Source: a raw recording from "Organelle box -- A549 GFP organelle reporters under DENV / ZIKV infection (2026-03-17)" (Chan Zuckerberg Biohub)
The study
Live A549 human lung adenocarcinoma cells, each well carrying one GFP-tagged organelle marker, were imaged in 3D every 6 hours on a spinning-disk confocal, in two uninfected wells, one Dengue-virus well and one Zika-virus well per marker.

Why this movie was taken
It is one uninfected control field (well A1) from a collection built to compare organelles with and without infection; with this marker there are 18 uninfected, 9 Dengue and 8 Zika fields. Nobody chose it for what it shows. Left: GFP-tagged NPM1, a nucleolus marker, as a maximum projection that may not span the whole cell depth, shown with gamma 0.7 and fixed contrast; the brightest parts can saturate. Right: label-free phase reconstructed from brightfield, one plane of the same field. There are only 5 frames, at 0, 6, 12, 18 and 24 h after the first, so cells can move, divide or detach unseen between them. Scale 0.353 µm per pixel. No correction for bleaching, drift or focus was added. Fields of one well may overlap and are not independent replicates.

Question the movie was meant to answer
Without virus, what do the NPM1 signal and the cells' form and number do over 24 h, as a baseline for the infected wells?

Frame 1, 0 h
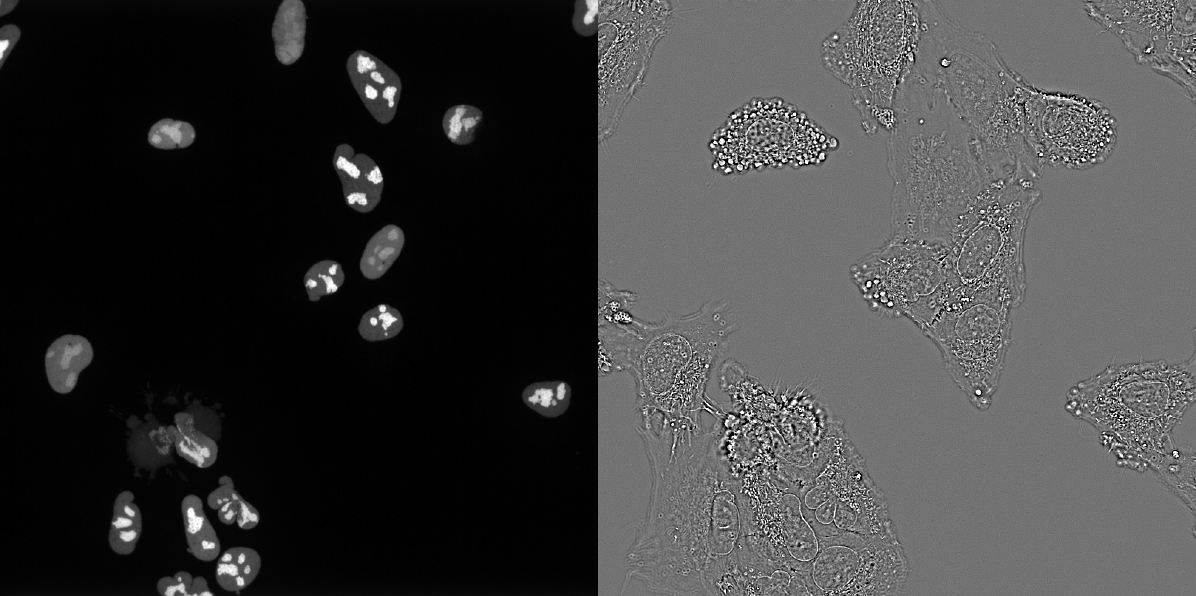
NPM1 is an abundant, RNA-binding pentameric protein that helps build the nucleolus's outer granular component, where pre-ribosomal subunits mature [PMC11312075]. Work elsewhere shows that nucleolar and oxidative stress shift it outward into the nucleoplasm within minutes [PMC5133708]. Its distribution therefore reports on the state of ribosome production, though not directly on its rate. This uninfected field tests how far that distribution, and cell shape and number, drift without virus.

At the start, most of these A549 cells are in interphase with assembled nucleoli: NPM1 fills several irregular, often lobed bodies per nucleus above a weaker nucleoplasmic pool. The cells already differ. A few nuclei hold more NPM1 in the nucleoplasm and less in their nucleoli, and one at the upper edge is almost uniform. Their total signal matches that of several neighbours, so weak tag expression alone does not explain them; nucleolar stress or another partition difference could.

One cell is probably finishing mitosis. In the lower cluster, two rounded, blebbed lobes lie side by side, each filled with dispersed NPM1 around a brighter, curled mass. In other cells NPM1 coats mitotic chromosomes [PMC4032110], so these are probably separated chromosome sets in late anaphase or telophase, although an interphase nucleus overlaps one of them.

The cells are sparse, with room to migrate and divide. One isolated cell is compact and studded with vesicles or blebs, probably stressed.

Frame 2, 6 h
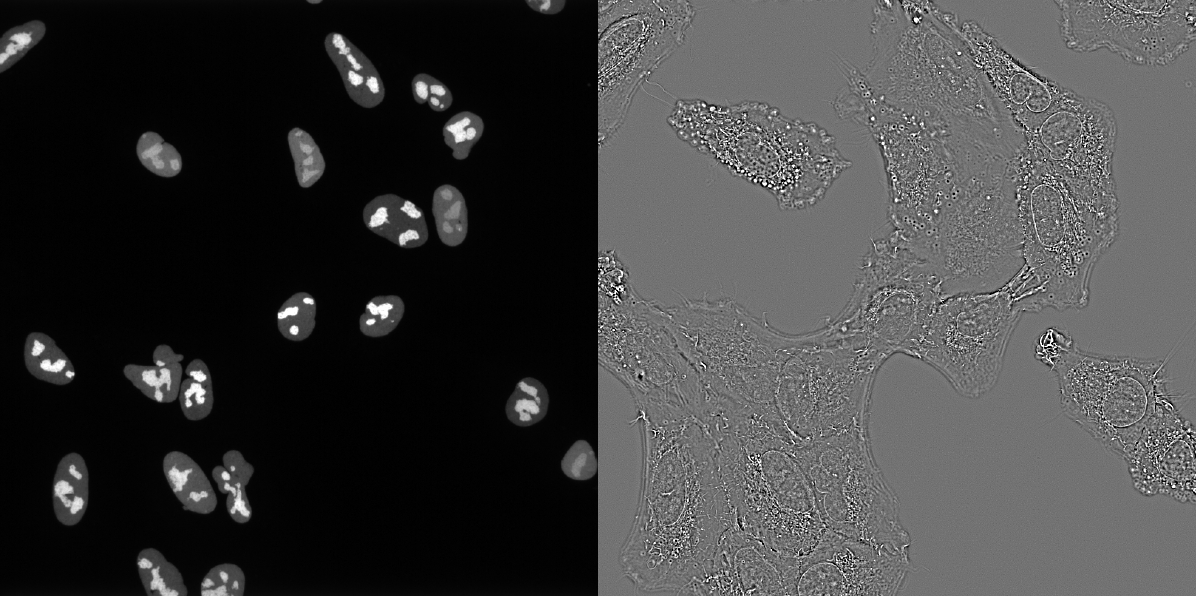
Over these 6 h the A549 cells spread, migrate and keep ribosome-producing nucleoli assembled. The two islands have joined into one sheet, probably as lamellipodia extended across the gap and new contacts formed, and cells now cover roughly 60% of the substrate instead of half. The isolated cell I called stressed has flattened into a broad, pointed shape, so its compaction was at least partly reversible. Its NPM1 still divides weakly between nucleolus and nucleoplasm, with a total nuclear signal close to that of ordinary neighbours, which makes a lasting difference in partition more plausible than brief stress or low tag expression.

In the central nuclei that can probably be matched, NPM1 still fills a few irregular bodies; one nucleus keeps its three while its outline becomes smoother. Although NPM1 molecules exchange quickly in other work, the nucleolar scaffold persists for hours.

The dividing pair in the lower cluster is gone, and flattened cells with intact nucleoli lie there. That fits completed mitosis, with NPM1 reimported and nucleoli rebuilt within 6 h, but the daughters cannot be told from their neighbours. Two small neighbouring nuclei at upper right, where one lay before, differ in size and NPM1 content, so migration pairs them at least as easily as division.

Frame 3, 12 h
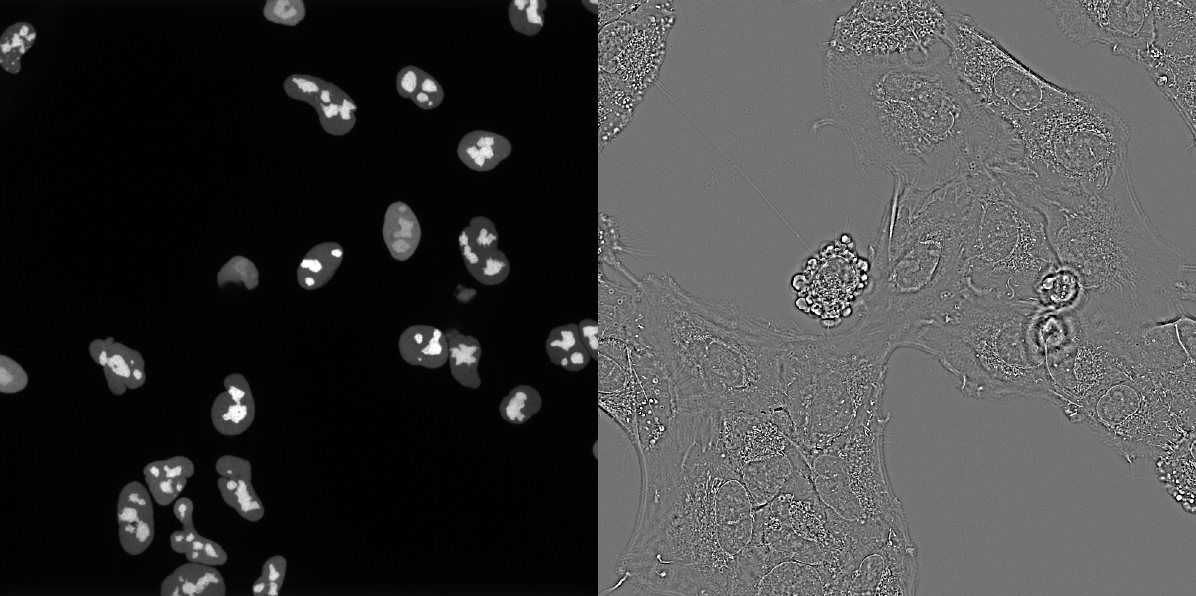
Most A549 cells keep migrating and joining while their nucleoli stay assembled, but one cell is in trouble. The isolated cell with dim nucleoli, if matched correctly, has moved toward the sheet, left a thin retraction fibre and contracted into a ball of blebs. Its NPM1 is now nearly even across a crescent-shaped nucleus, partly perhaps because the rounded cell lifts it out of the imaged depth. Mitotic NPM1 would fill the whole cell, yet almost none lies outside this nucleus, so severe stress or early apoptosis is likelier. The recovery I inferred at 6 h was therefore temporary, and stress may now add to its weak nucleolar partition.

The right-hand cells now join the sheet. Two small refractile bodies lie over the junction with only faint NPM1 scraps nearby; they are probably dead-cell remnants, as a similar body already sat at the cell tip at 6 h, though newly divided cells cannot be excluded.

In the best-matched central nucleus, three nucleoli keep their arrangement while the nucleus turns and elongates, so the nucleolar pattern outlasts cell movement.

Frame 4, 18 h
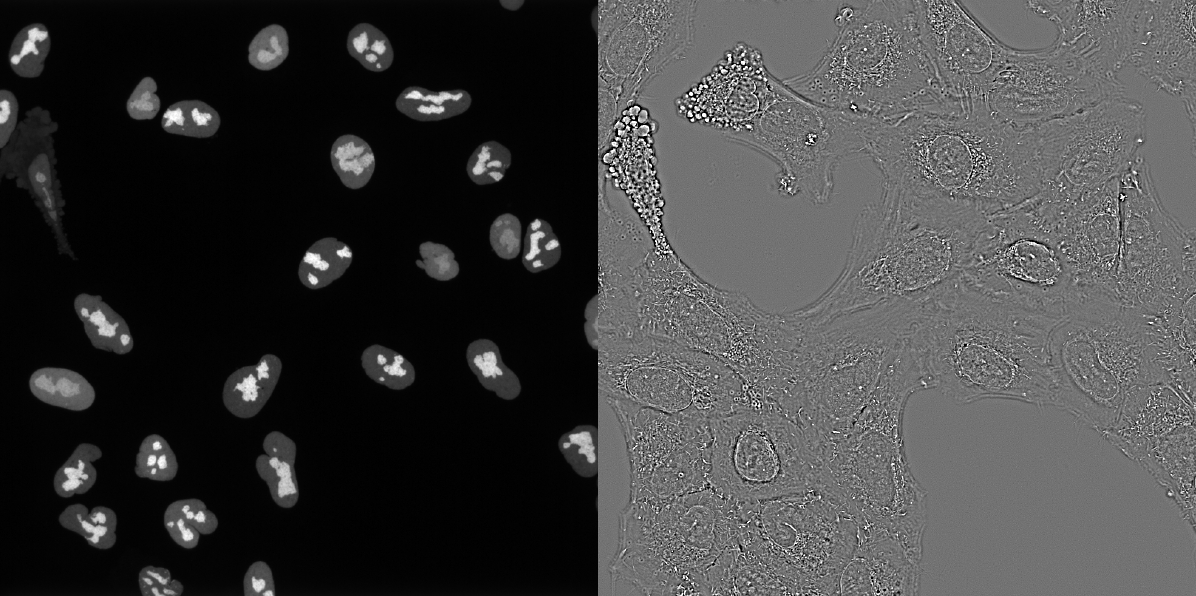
One cell in the sheet has probably divided while nearly all the others keep their nucleoli assembled. Since 0 h a nucleus there has held dim nucleoli in a bright nucleoplasm; in its neighbourhood there are now two such nuclei of equal size (about 143 µm²), each with about half the NPM1 it held at 12 h. If they are its daughters, the weak nucleolar partition passed through mitosis, so it belongs to the lineage and is not a passing stress. The best-matched central nucleus still holds its three nucleoli in the same arrangement but has grown by about a third, as a nucleus approaching division might. The refractile pair is gone, as loose dead-cell remnants would be.

A vesicle-filled, spindly cell at the left edge differs: NPM1 signal fills its cytoplasm, while a faint, elongated nucleus keeps only a small NPM1 spot and streak. Other vesicle-filled cells show no such cytoplasmic signal, so autofluorescence is unlikely; unfinished import after mitosis or leakage through a damaged nuclear envelope could each explain it.

The blebbing cell may have respread as the granular cell now touching a neighbour, whose lobed nucleus has regained faint nucleoli; its bright nucleoplasm matches far better than the spindly cell's. If so, it had not been committed to apoptosis. Slightly more nuclei are visible, but cells also cross the field edges.

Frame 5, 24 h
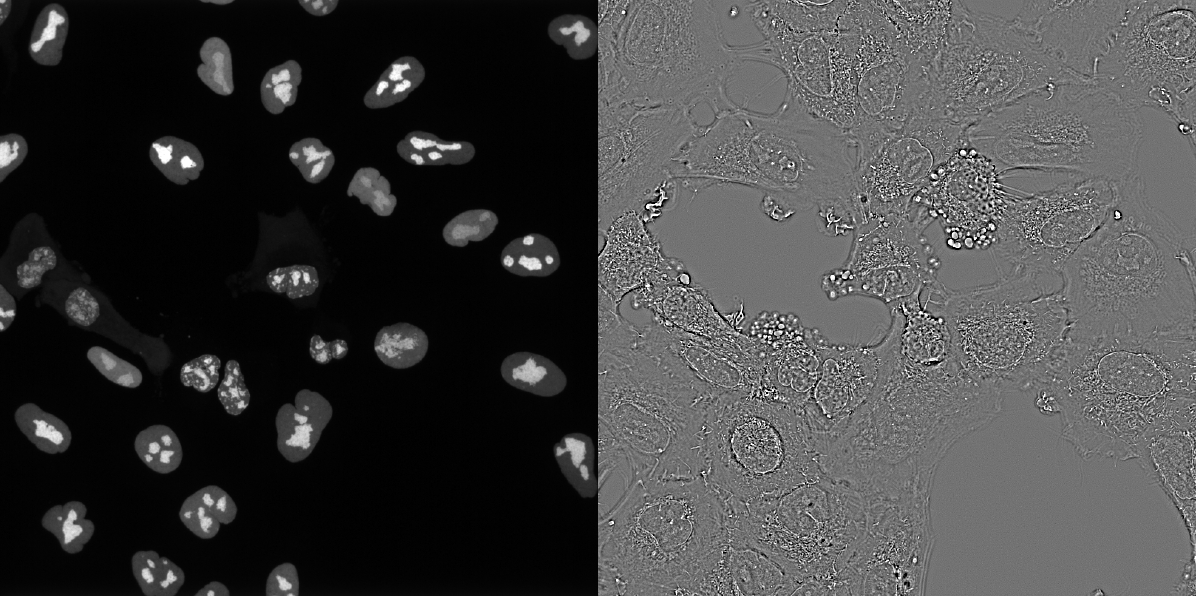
Several A549 cells have probably just left mitosis and are rebuilding their nucleoli. Six nuclei now combine larger NPM1 bodies with many fine foci; four form two close pairs whose members hold nearly equal amounts of NPM1 (within about 10%), as sisters would, and faint NPM1 fills the cytoplasm around some of them. Mitosis disperses NPM1, and elsewhere returning nucleolar proteins gather in prenucleolar bodies as nucleoli reform [PMC5023730]. Unfinished import would explain the cytoplasmic signal, and granular, blebbed edges fit daughters respreading. In another uninfected field of this experiment, an isolated cell with compact nucleoli was replaced within 6 h by just such a matched, speckled pair, which supports this reading. The divisions here fell between frames, and stress-induced nucleolar fragmentation remains possible, especially in the small, two-lobed nucleus.

The central nucleus with three lasting nucleoli is no longer found and a speckled nucleus lies close to its place, so it may have been one of the mothers. Beside these cells, a large round nucleus has a ragged, loosened nucleolus and may be nearing mitosis.

Elsewhere, nucleoli remain assembled, including the dim ones of the weakly partitioning nuclei. Slightly more nuclei are visible, consistent with division but also with migration into the field. As a baseline, speckled or cytoplasmic NPM1 therefore does not require virus.

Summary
NPM1 exchanges rapidly through the granular component of the nucleolus, where ribosomal subunits mature, while the nucleolus itself lasts through interphase and is taken apart at mitosis. Here, most uninfected A549 cells kept a few irregular NPM1-filled nucleoli above a weaker nucleoplasmic pool in every frame, and one probably matched nucleus held its three from 6 to 18 h. The cells were active meanwhile: two islands joined by 6 h, the right-hand cells joined by 12 h, and the sheet spread from about half of the field to about 85%, leaving gaps at 24 h. Division interrupts the steady state. A pair at 0 h was probably caught in late anaphase or telophase, with NPM1 dispersed through both halves around curled chromosome masses. By 24 h about six nuclei carried fine NPM1 foci, some in cytoplasm still faintly filled with NPM1, as expected in early G1. A spindly cell at 18 h also had cytoplasmic NPM1, from recent mitosis or damage. A granular cell flattened by 6 h and a probable match was blebbing at 12 h; its later fate is uncertain.

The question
The movie answers partly. All five frames show that, without virus, NPM1 stays mainly nucleolar in most cells, with no field-wide loss or redistribution. Cells stay mostly spread, yet granular or blebbing cells also occur without virus (0, 12, 18 and 24 h). Visible nuclei, including edge nuclei, rise from roughly 20 to 34, and three other uninfected fields also gain nuclei; division contributes, but migration into the field may too. Speckled and cytoplasmic NPM1 therefore belong to the baseline (0, 18 and 24 h here, and in the other uninfected fields). Six-hour gaps prevent division or death rates, saturation in the brightest nucleoli limits nucleolar quantification, and one field cannot represent the well.

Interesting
1. Four to seven nuclei per frame, including edge nuclei, have dim nucleoli but a nucleoplasm brighter than most neighbours'. Their total NPM1 is ordinary, so low tag expression, which I first considered, fits poorly; NPM1 partitions less strongly into these nucleoli. One such nucleus probably divided between 12 and 18 h into two equal nuclei with the same pattern and half its NPM1 each, so the trait may be inherited, for example through a different tagged allele or clone. I am confident of the pattern, moderately of the division, and guessing at the cause. Frequent tracking with total-NPM1 staining and nascent-rRNA labelling would test it.

2. At 24 h, the speckled nuclei cluster near the remaining gap, with two close pairs matched in NPM1 content. Neighbours may have divided at similar times, perhaps helped by free space, or shared a local stress. Early G1 is likely; synchrony is a guess. Imaging every 5–10 minutes with a DNA and cell-cycle reporter would separate these.

3. Blebbing may be reversible: granular cells with lobed nuclei and dim nucleoli recur at 18 and 24 h after the 12 h ball. One cell may repeatedly contract and respread, but the 24 h cell could equally be one of the probable daughters seen at 18 h. Frequent tracking with caspase and membrane-integrity reporters would distinguish recovery from separate dying cells.

